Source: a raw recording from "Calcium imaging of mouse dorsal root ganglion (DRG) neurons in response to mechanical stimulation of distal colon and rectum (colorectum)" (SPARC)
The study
The authors image whole DRGs ex vivo, still connected to the colorectum, to characterise colorectal sensory neurons. The colorectum is distended (15 and 60 mmHg), sheared by fluid flow (20-30 ml/min) and exposed to chemicals, in 32-34°C Krebs solution.

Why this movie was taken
It is one of many recordings, across ganglia and animals, collected to locate neurons responding to each stimulus. This one is the L5 DRG of a male mouse (25.8 weeks, saline group); the file name indicates mucosal shear. VGLUT2 sensory neurons express GCaMP6f (brighter when calcium rises); only a small share of a ganglion's neurons serve the colon. Top: widefield fluorescence, reduced in size. Bottom: same field, aligned, each spot's rise over baseline relative to its surroundings (black none, white 4%), lightly smoothed. It hides field-wide changes; movement, focus shifts or debris can light it up, and rings or crescents during shifts are probably dust. 175 frames, 0-34.8 s, one in 12 of 2100 kept, so brief events can be missed. Stimulus onset and scale are not recorded; the record's pixel size and frame rate do not fit this file.

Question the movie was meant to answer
Do any neurons in this ganglion change calcium during colorectal mucosal shear, and if so which and when? It was not selected for its content and may be uneventful.

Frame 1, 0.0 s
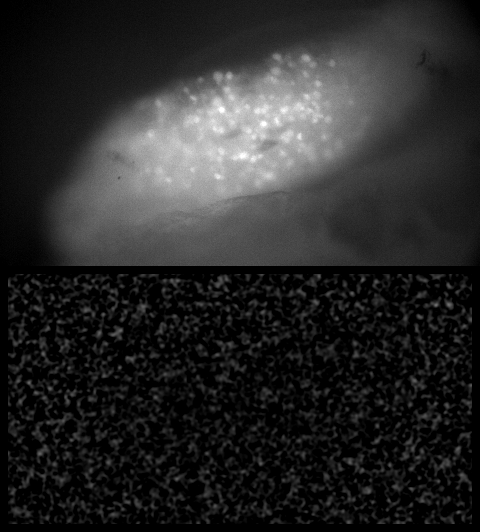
The L5 dorsal root ganglion holds the cell bodies of sensory neurons that link the body to the spinal cord. Each soma sends a single axon that splits, with one branch running to a peripheral target and the other to the cord. A few of these neurons innervate the colorectum. When flow shears the mucosa, force on their endings may open mechanosensitive channels, directly or through signals from the epithelium. Spikes that reach or invade the soma would open voltage-gated calcium channels there, and GCaMP6f would brighten quickly, then fade over roughly a second or longer as calcium is cleared.

At the start, many VGLUT2-lineage somata stand out as round bright spots packed in the middle of the ganglion, over a haze that probably comes from deeper, out-of-focus cells. Their uneven brightness probably reflects differences in GCaMP6f expression, depth and resting calcium, so a bright soma is not necessarily a firing one. The paler ends, with few resolved somata, are probably mostly axons entering and leaving. The rise-over-baseline map shows only fine grain spread equally inside and outside the ganglion, with no soma-sized spot. No neuron is detectably active above baseline yet, and whether shear has begun is unknown.

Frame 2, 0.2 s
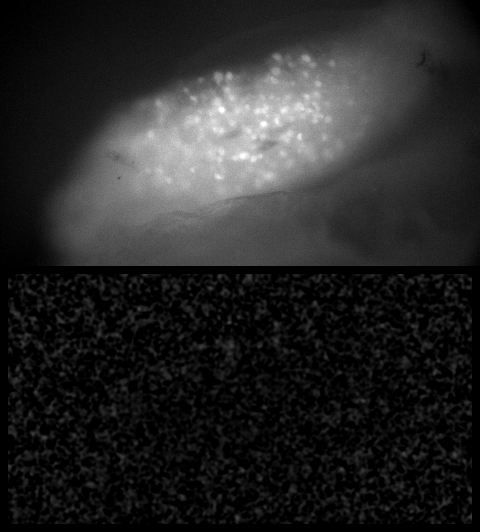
The ganglion's resolved neurons show no discrete calcium event over this fifth of a second. The same somata hold the same relative brightness, and the rise-over-baseline map shows mostly fine grain, weaker than before. The one exception is a faint, diffuse lift around the somata along the upper edge of the ganglion, wider than one cell. Calcium entering during a burst of spikes would stay in one soma and decay over many such intervals, so it should appear as a compact spot that persists from frame to frame. None does.

The silence says little about shear sensitivity yet. The flow may not have started, or the few colonic afferents here may lie out of focus. In a similar preparation a single spike usually raised somatic GCaMP6f by more than 3% and faded within 1-2 s [PMC6513768], so even one spike in a focused soma should be detectable if a kept frame falls near its peak. DRG somata generally fire little without input from their endings, so a quiet field is what an unstimulated ganglion would probably look like.

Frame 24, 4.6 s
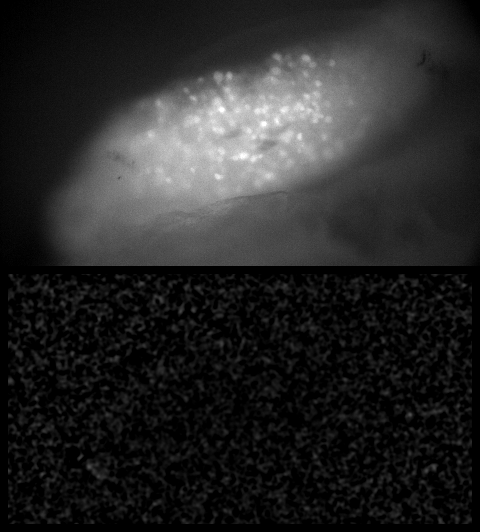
The ganglion's resolved neurons remain without a discrete calcium event for these 4.4 s. They keep their relative brightness, and none shows the sharp, soma-sized rise that lingers after a burst of spikes. A slight, diffuse lift around the upper-edge somata, wider than one cell, is strongest near 1.2-1.8 s and subsides only gradually, to about 4 s. Those somata dim by roughly half a percent meanwhile as the whole field dims slightly, so bleaching or slow focus drift explains the lift better than firing.

The one new candidate lies in the pale end, beyond the small dark speck and probably in an axon-rich region. A faint patch emerges at 3.6-3.8 s and is plain from 4.0 to 4.6 s, but it slides toward the ganglion's tip by about a soma width over that time. It is ragged, wider than most resolved somata and has none visible beneath it. A firing neuron would brighten in place, so a patch that travels is more likely drifting material or a local tissue movement than calcium entry.

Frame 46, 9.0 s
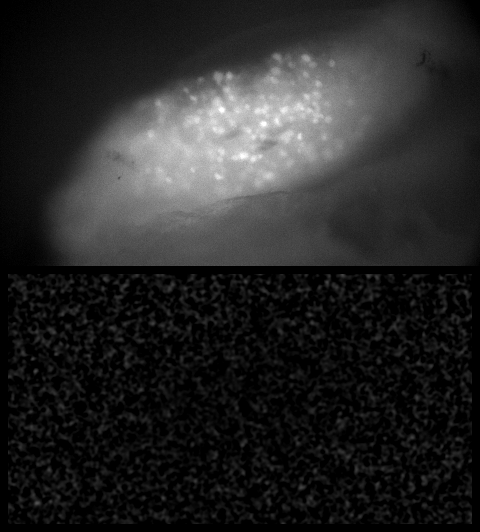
The ganglion's resolved neurons show no spike-like calcium event from 4.6 to 9.0 s. They keep their relative brightness, and no compact, soma-sized rise appears and lingers. The grain is weakest over the bright, cell-rich middle, where even a modest transient in an in-focus soma should show best, so the quiet there is more informative than at the dim ends.

The candidate patch in the pale end fades by about 5.2 s and does not return by 9.0 s. It had already changed place, and its loss coincides with a barely measurable shift of the whole tissue around 5 s, about a hundredth of a soma width. Movement or drifting material is therefore likelier than a neuron that fired.

That shift may itself matter. Other shear recordings from this series show a similar small displacement at about 5 to 9 s, so it could be fluid starting to push on the colorectum and tugging on the attached nerve. If so, flow begins near 5 s and no resolved neuron gives a prompt, spike-sized response to its onset.

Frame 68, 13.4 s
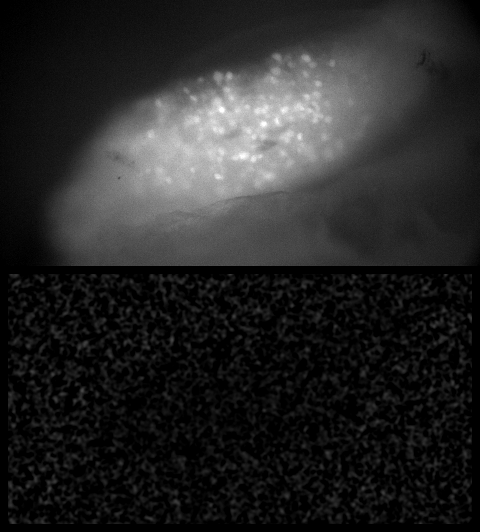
The ganglion's neurons show no spike-like calcium event from 9.0 to 13.4 s. The resolved somata keep their relative brightness, and no soma-sized calcium rise appears and persists. Faint smudges toward the pale end near 11 to 12 s change shape and place between samples and barely exceed the grain, so they do not count as firing. The earlier candidate patch does not return, which leaves it without further support as a neuron.

More than 13 s of quiet also suggests that few, if any, in-focus neurons are firing spontaneous bursts, even though dissection cuts many peripheral axons and injury can make DRG neurons fire. A later burst would therefore stand out clearly. The exception is a neuron firing steadily throughout: its calcium would sit at a raised plateau and be absorbed into the baseline. If the small tissue shift near 5 s marks flow onset, shear has now lasted about 8 s without recruiting a clear responder here, but that timing is only inferred.

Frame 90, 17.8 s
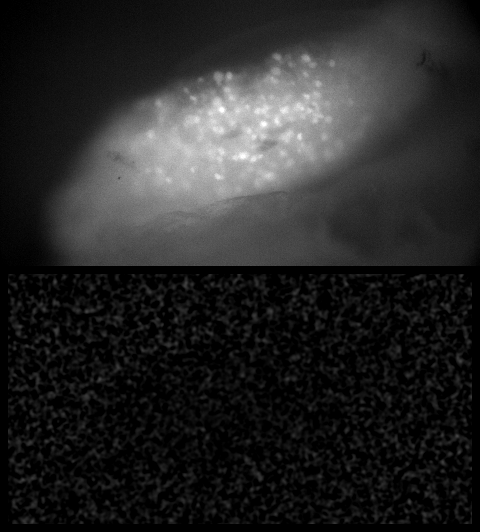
One dim neuron in the cell-rich middle, near one of the brightest somata, may be gaining calcium very slowly, while the other resolved neurons show no event from 13.4 to 17.8 s. Averaged over these 4 s, its soma-sized spot stands about 1% higher against its surroundings than in the first 5 s, although the grain still hides it in most single frames. No step or spike-like onset marks the change. Slow calcium entry could cause it, but so could slower bleaching of this cell than of the haze around it. A speck in the pale end at 14.2 s and a faint streak near the lower crease at 17.8 s barely exceed the grain and match no distinct soma.

If shear was already on, the other somata's silence argues against sustained, strong firing in any in-focus colonic afferent. Even one spike should raise a focused soma by about 3% [PMC6513768], so a rapidly adapting afferent that fired once or twice at flow onset would probably have shown, unless it lay deep or its rise was diluted by haze.

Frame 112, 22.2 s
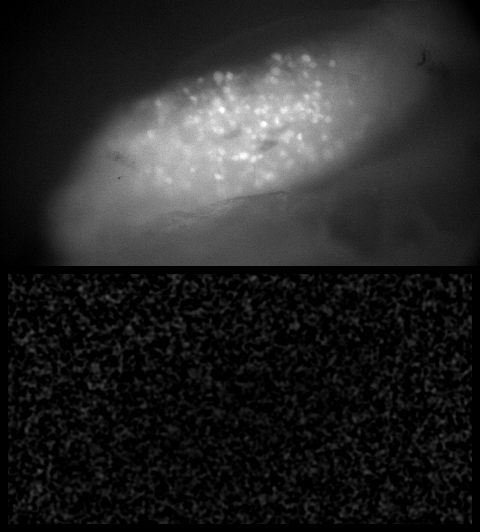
The same dim neuron in the cell-rich middle stays slightly raised from 17.8 to 22.2 s, about 1% above its surroundings relative to the opening seconds, while the other resolved somata show no event. Its spot emerges from the grain near 19.5 s and again near 22 s, then sinks back. The underlying level hardly changes, so noise around a small, steady elevation explains that flicker better than repeated firing, in which each spike should give a jump of about 3% and a decay. The faint streak by the lower crease does not persist, so it was probably noise or slight tissue movement.

A slow climb invites thought of indirect signalling. In isolated enterochromaffin cells, shear raises calcium within moments and serotonin release then lasts for seconds [PMC6340920]; serotonin can excite nearby sensory endings, so a response to flow could lag its onset. One weak, gradual rise is not enough to claim this. Most of these somata probably innervate other tissues: in an earlier survey only 7 of 791 mechanosensitive colorectal afferents lay in L5, and none of those answered shear [PMC6513768].

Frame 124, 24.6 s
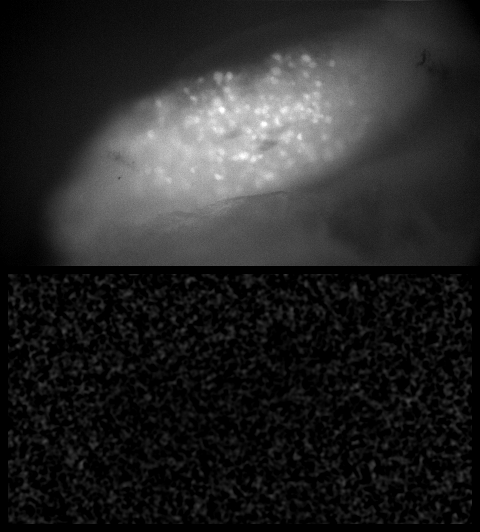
The dim neuron in the cell-rich middle remains slightly raised, a little over 1% against its surroundings, from 22.2 to 24.6 s; the other resolved somata keep their relative brightness, and none shows a spike-like rise. The elevation is steady rather than punctuated, which favours slow calcium entry or a slow optical change over a train of resolvable spikes.

A faint smudge in the pale, probably axon-rich end, beyond the small dark speck, falls in about the same place at 24.2 and 24.6 s. It barely exceeds the grain and has no resolved soma beneath it, so chance overlap of noise is the likelier reading.

GCaMP6f can sum closely spaced spikes, so a slowly adapting afferent firing fast enough under steady flow should climb to a plateau. In another shear recording of this same ganglion, three neurons do climb by about 5-6% over a few seconds. Nothing here approaches that, so any recruitment of focused neurons is much weaker in this run, provided flow is on.

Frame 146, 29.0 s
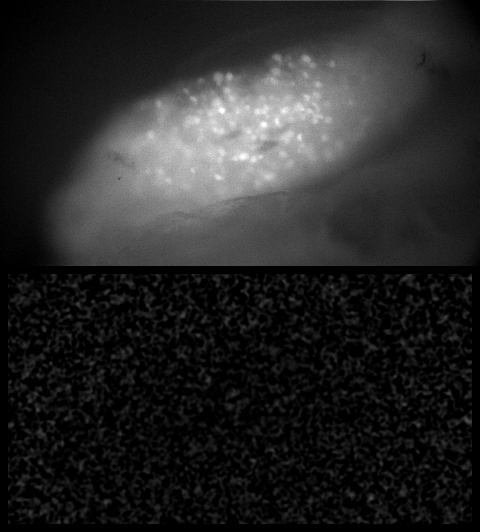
The whole ganglion is displaced between about 26.2 and 26.8 s, by only about a fifteenth of a soma width, and stays displaced. Somata, crease and dark specks shift together, so the tissue or the stage moved, not single cells. Probably the load on the attached colorectum changed. Three other shear recordings show the same pairing of an early shift with one 21-22 s later, matching the faint shift here near 5 s, so flow probably ran from about 5 to 26.6 s and has now stopped. No resolved neuron fires at this inferred offset.

A ragged smudge in the pale end, beyond the small dark speck, appears at 26.8 s and lasts to 28.2 s, directly after the displacement. Similar streaks light the same site in other recordings of this ganglion, including one made during distension, and they have no soma shape. Movement of a textured patch of tissue or of material on it is a better explanation than calcium entry in a deep neuron.

The dim neuron in the cell-rich middle continues at about 1.6% above its surroundings, with no jump at the displacement, which argues against movement as the source of its rise.

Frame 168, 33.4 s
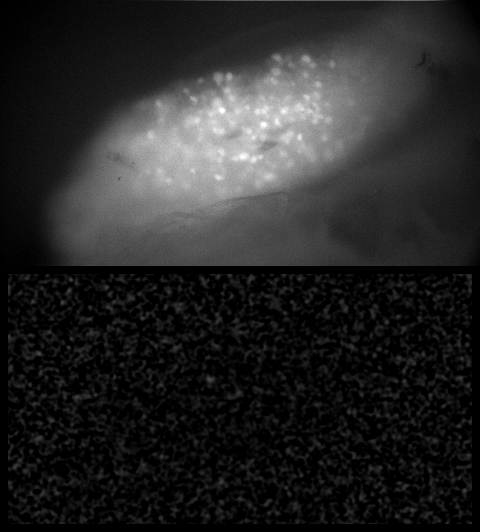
The dim neuron in the cell-rich middle keeps climbing slowly, to about 2% above its surroundings by 33 s, while the other resolved somata show no spike-like event. Its compact spot is now plain in most samples from 29.4 s, and the dips near 30.4 and 32.6 s are within the grain rather than real pauses. The level extends a gradual rise that was already present by mid-recording, so nothing starts here.

Its fixed place, soma size and smooth course make it a better candidate than the ragged smudge in the pale end. Tissue displacement is an unlikely cause, because the rise began long before the tissue shifted and did not jump with it. Slow calcium accumulation, from a small sustained depolarisation or reduced clearance, would fit. So would a cell that bleaches less than its surroundings or creeps into focus, since about half of the relative rise comes from dimming around it.

If flow stopped near 26.6 s, the cell does not recover afterwards, which gives no support for a response that follows shear. Separate spikes are not resolved at all.

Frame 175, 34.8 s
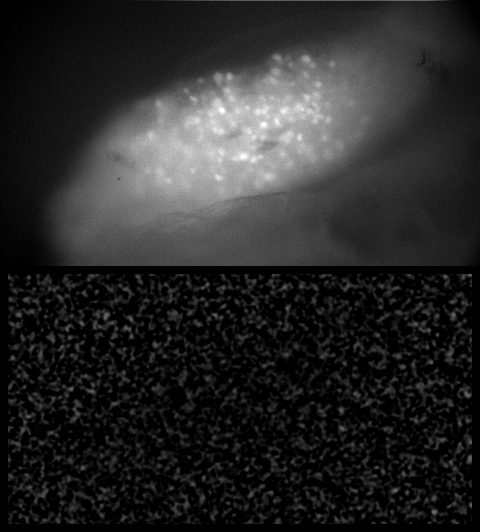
The dim neuron in the cell-rich middle ends the recording at its highest level, a little over 2% above its surroundings relative to the opening seconds, while the other resolved somata stay without a spike-like event. Its soma-sized spot holds its place in every sample from 33.4 to 34.6 s. It is lost at 34.8 s only because the map's last frame, like its first, carries stronger grain across the whole field, so this does not show that calcium fell.

No other resolved soma drifts this far, so the rise is a real property of this spot rather than noise. Its meaning is less certain. A slow gain of resting calcium would produce it, as could unequal bleaching or local focus creep. Single spikes would show as jumps of about 3% that fade in 1-2 s [PMC6513768], and none is seen. The climb runs through both small tissue shifts without turning, so it cannot be tied to shear, and the recording ends with no clear shear responder.

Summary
In the L5 DRG, each sensory soma connects by one branching axon to a peripheral target and the spinal cord. If mucosal shear excites a colorectal ending, spikes that invade its soma should admit calcium and brighten GCaMP6f, then fade as calcium is cleared.

Over 34.8 s the VGLUT2-lineage neurons were almost uniformly quiet, with no sharp, soma-sized rise followed by decay. One dim soma near a very bright one in the cell-rich middle climbed slowly and smoothly, to about 2% above its surroundings by the end. It was detectable by averaging from about 14 s and plain from 29 s. About half of that rise came from dimming of the surroundings. A ragged patch in the pale, probably axon-rich end at 3.8-4.8 s travelled as it glowed, and a smudge there from 26.8 to 28.2 s followed a displacement of the whole tissue; neither behaves like a neuron. That displacement, at 26.2-26.8 s, was about a fifteenth of a soma width. With a much fainter shift near 5 s, it matches a 21-22 s pairing in three other shear recordings, so flow probably ran between the two.

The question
No resolved neuron shows a clear calcium response to shear; the quiet maps at 9.0 and 17.8 s are typical. Stimulus times are not recorded, but the tissue shifts suggest flow from about 5 to 26.6 s, and no soma changes at either time. The one slow riser runs through both shifts and does not recover after the second, so I cannot assign it to shear. The silence is informative: a single spike usually gives more than 3% in this kind of preparation [PMC6513768], a size that should stand out here. In another shear recording of this same ganglion three neurons rose by about 5-6%, and none of those three places rises here. Few responders are expected in L5, where an earlier survey found 7 of 791 mechanosensitive colorectal afferents and none that answered shear [PMC6513768]. Deep neurons, brief events between kept frames, steady firing and field-wide changes could still be missed.

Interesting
1. The slow riser could be gaining resting calcium. The rise is secure, because no other resolved soma drifts as far and neither displacement nor a general focus change accounts for it. Its cause is not: unequal bleaching or local focus creep could mimic it. A calcium-insensitive second colour and a no-flow recording of the same cell would decide.

2. Three somata at sites that responded in the other shear run stayed silent here. That could mean adaptation, weaker flow or a different part of the mucosa being swept, or that those rises were not caused by shear. Confidence in the difference is high, in the reason low. Repeat runs with logged flow, following the same cells, would separate these.

3. The resolved neurons show no clear spontaneous spikes or bursts, although the preparation probably cuts many axons. This suggests low spontaneous excitability at this time after dissection, though steady firing would be hidden in the baseline. A brief high-potassium challenge at the end would confirm that the silent cells can respond.

